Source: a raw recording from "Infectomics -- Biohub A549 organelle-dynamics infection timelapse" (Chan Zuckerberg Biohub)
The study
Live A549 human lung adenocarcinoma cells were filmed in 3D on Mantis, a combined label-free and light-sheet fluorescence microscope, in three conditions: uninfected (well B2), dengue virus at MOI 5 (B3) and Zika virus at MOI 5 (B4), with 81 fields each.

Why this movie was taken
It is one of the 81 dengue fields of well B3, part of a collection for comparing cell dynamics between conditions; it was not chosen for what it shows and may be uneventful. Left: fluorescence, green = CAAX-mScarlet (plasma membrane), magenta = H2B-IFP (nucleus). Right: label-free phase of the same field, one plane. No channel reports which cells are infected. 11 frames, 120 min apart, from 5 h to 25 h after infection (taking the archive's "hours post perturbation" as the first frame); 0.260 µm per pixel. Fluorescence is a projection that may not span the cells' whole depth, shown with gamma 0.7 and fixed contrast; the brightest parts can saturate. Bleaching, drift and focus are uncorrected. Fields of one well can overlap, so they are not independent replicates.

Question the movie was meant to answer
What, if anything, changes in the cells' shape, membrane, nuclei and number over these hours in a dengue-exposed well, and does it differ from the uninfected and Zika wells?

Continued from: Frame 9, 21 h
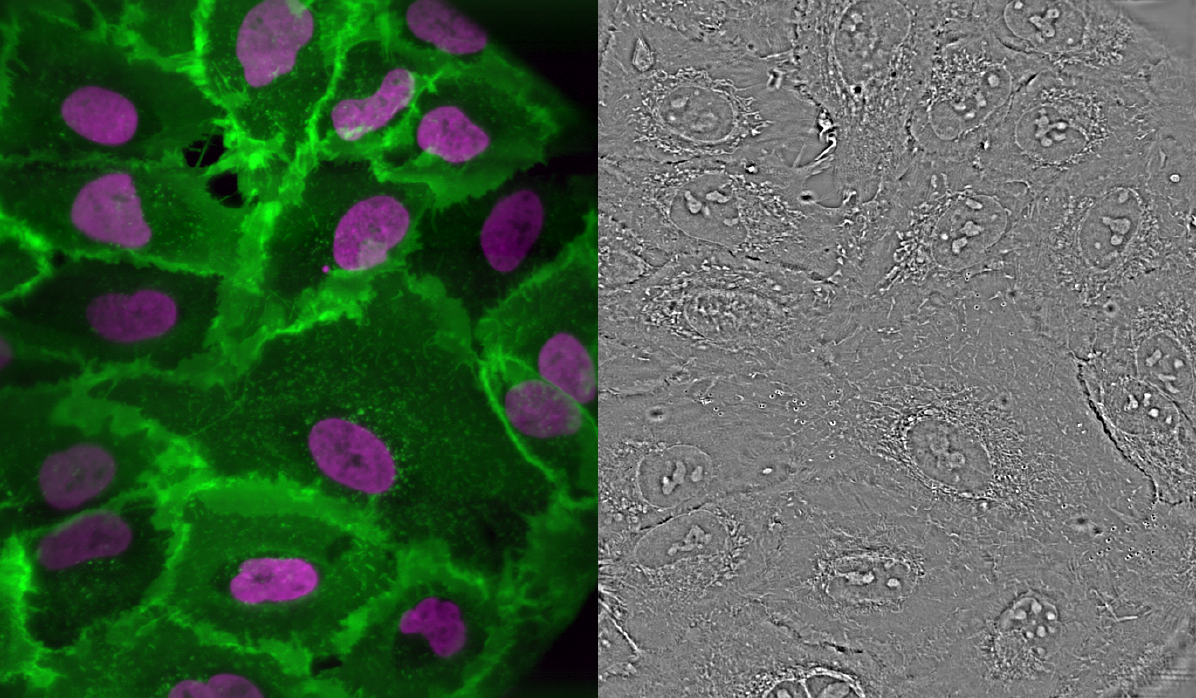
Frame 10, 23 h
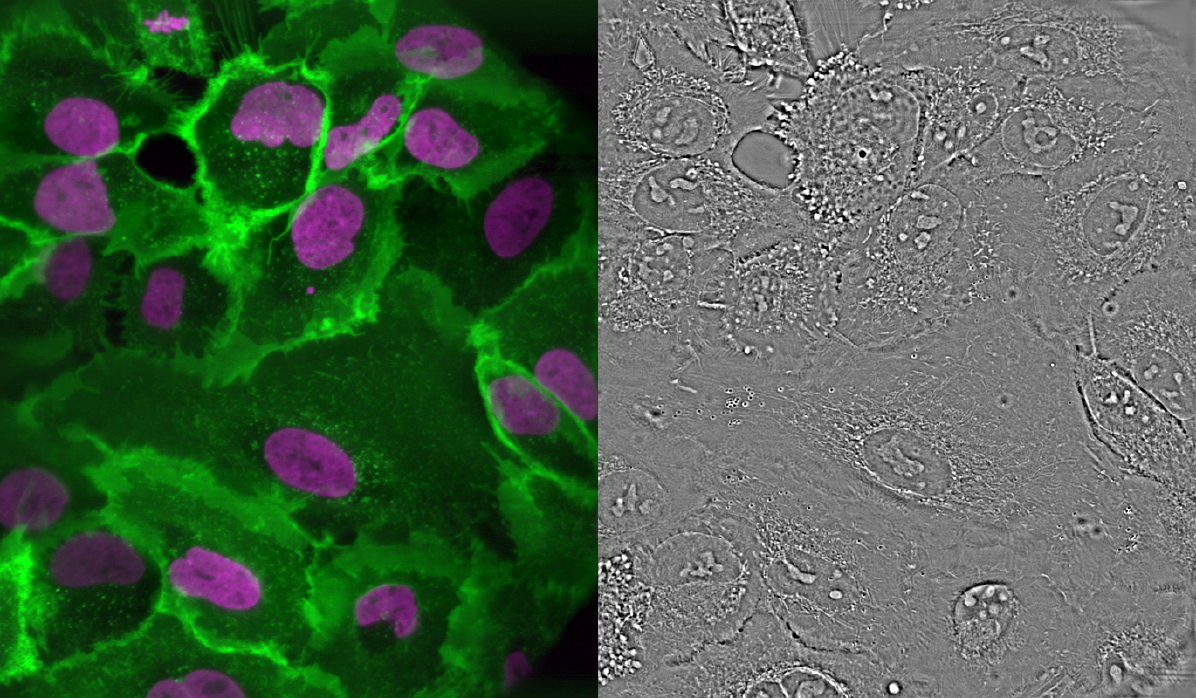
Mitosis continues at 23 h. The dim cell left of centre has probably divided: its single bean-shaped nucleus of about 247 µm² is replaced by two smaller, similarly dim nuclei of about 165 and 141 µm², each with somewhat over half its H2B signal, and a fibre-crossed gap lies between the cells. A dim nucleus was partly visible at the field edge at 21 h, so a neighbour moving in can't be excluded. At the upper edge, another cell carries condensed H2B in a ragged, metaphase-like bar, surrounded by radiating membrane fibres.

Beside it, the long upper wedge cell has drawn in to a compact, CAAX-rimmed body, opening a smooth-edged gap. Its nucleus is broad and scalloped, and phase shows refractile granules or blebs crowding its margin. Its chromatin is neither a plate nor fragmented, so retraction, early rounding or early injury all remain possible. Similar blebs appear on a cell at the lower left edge. Two such cells are worth watching, but can't be attributed to dengue.

The micronucleus has separated farther from its nucleus but stays within the same cell.

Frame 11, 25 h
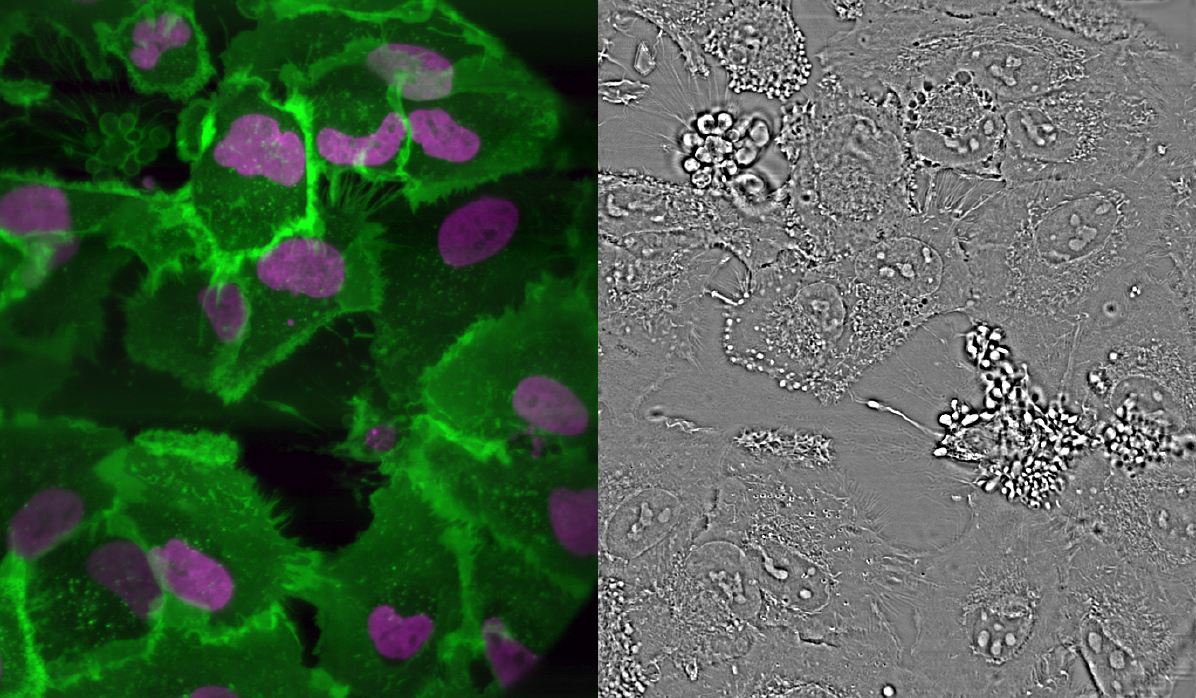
Cell death is now clear, for the first time in this movie. The large central cell, well spread at 23 h with a smooth nucleus of about 340 µm² and loose but visible nucleolar material, has collapsed within two hours. That nucleus is gone, and bare substrate and thin membrane remnants replace much of its sheet. Beside the gap lie a dim H2B body of about 40 µm² with a dense spot and a mass of refractile blebs in phase. Shrinkage, blebbing and chromatin condensation fit apoptosis. A second bleb mass with faint H2B fragments nearby may be another dying cell, possibly the narrow CAAX-rimmed one. At upper left, a cluster of CAAX-lined blebs lies near where a nucleus has disappeared, probably a further death.

The daughter with the bent nucleus now carries a row of rounded, dark vesicles around a thick granular zone in phase, although its nucleus and nucleoli are intact. This looks like early vacuolation, but what the vesicles are is not reported by either marker.

The metaphase-like cell at the upper edge now has lobed chromatin in a contracted body, so mitotic exit is plausible but division unproven. The scalloped wedge cell survives, weakening early injury.

Late deaths could reflect dengue, but light stress or ordinary turnover could too; the uninfected wells must decide.

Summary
These A549 cells form a loose epithelial sheet that repairs itself by spreading lamellae, sliding past neighbours and drawing out membrane fibres between separating cells. Their nuclei bend and relax as the cells move. From 5 to 9 h the sheet closed its upper gap and filled spaces around a rounding cell. That cell entered mitosis near 7 h and looked divided at 9 h, but by 11–13 h it had become binucleate, most likely through furrow regression. Mitosis continued: a metaphase plate appeared at 15 h, two daughters at 17 h that remained separate at 21 h, and a probable division plus a metaphase-like cell at 23 h. I saw no clear death through 23 h. By 25 h the large central cell had collapsed into refractile blebs with a small H2B remnant, consistent with apoptosis, and two other bleb clusters probably mark further deaths. Refractile, bleb-like area in phase rose from 2% to 9% of the field in those two hours. The sheet reopened there, while most surviving cells stayed spread with intact nuclei and nucleoli.

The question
Cell shape, contacts and nuclear form change throughout, but through 21 h in ways also seen in uninfected fields. Mitotic figures from 7 to 23 h argue against a well-wide cell-cycle arrest. Visible nuclei stayed near constant (21 at 5 h, 18 at 25 h), whereas two uninfected fields rose from 13–14 to 21; those started sparser, and cells cross the field edges, so this is weak evidence.

The late deaths do differ from the controls examined. Neither uninfected field showed a bleb-like collapse of this kind through 25 h, and their refractile area at 25 h stayed below 1%. Two other dengue fields rose to about 7% and 11% by 25 h, and one contained heavily vacuolated cells with intact nuclei; one of these fields already had some refractile bodies early on. One Zika field showed H2B-fragmented, blebbing cells from about 15 h, earlier than the dengue collapse here. This makes light stress alone or ordinary turnover less likely causes, and fits virus-driven death arriving after viral protease activity builds up, which a reporter in another cell line placed from about 8 h with half-maximum near 14 h [PMC9640912]. It remains a comparison of a few fields from one well per condition, with no infection marker, so dengue as the cause of any given death is not shown.

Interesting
1. The central cell died between 23 and 25 h, apparently beside at least one other dying cell. Clustering could mean local infection, death signals between neighbours or chance. I'm confident of this death, less so of the others. Viral antigen and caspase-3 staining after imaging, plus spatial death statistics across all wells, would test it.

2. The same cell held one large, compact nucleolus at 5–15 h, about 14–18 µm², which broke into a loose reticulate patch with half the phase contrast between 15 and 17 h and stayed that way until death six to eight hours later. Other nuclei kept crisp nucleoli, so a focus change is unlikely. Nucleolar stress is possible, and Zika infection disrupts nucleoli in neural cells [PMC5709411], but milder loosening also occurs in an uninfected nucleus, so a cell-cycle change is a real alternative. A nucleolar marker such as fibrillarin, with infection read out in the same cells, could decide.

3. One cell probably became binucleate between 9 and 13 h, while another retained a probable micronucleus for 20 h. Both probably reflect the chromosomal instability of this line; a cell with two abutting nuclei also persists in an uninfected field. I'm fairly confident of the binucleation, less of its route. Shorter intervals with a midbody marker, and failure rates compared between wells, would test a dengue contribution.

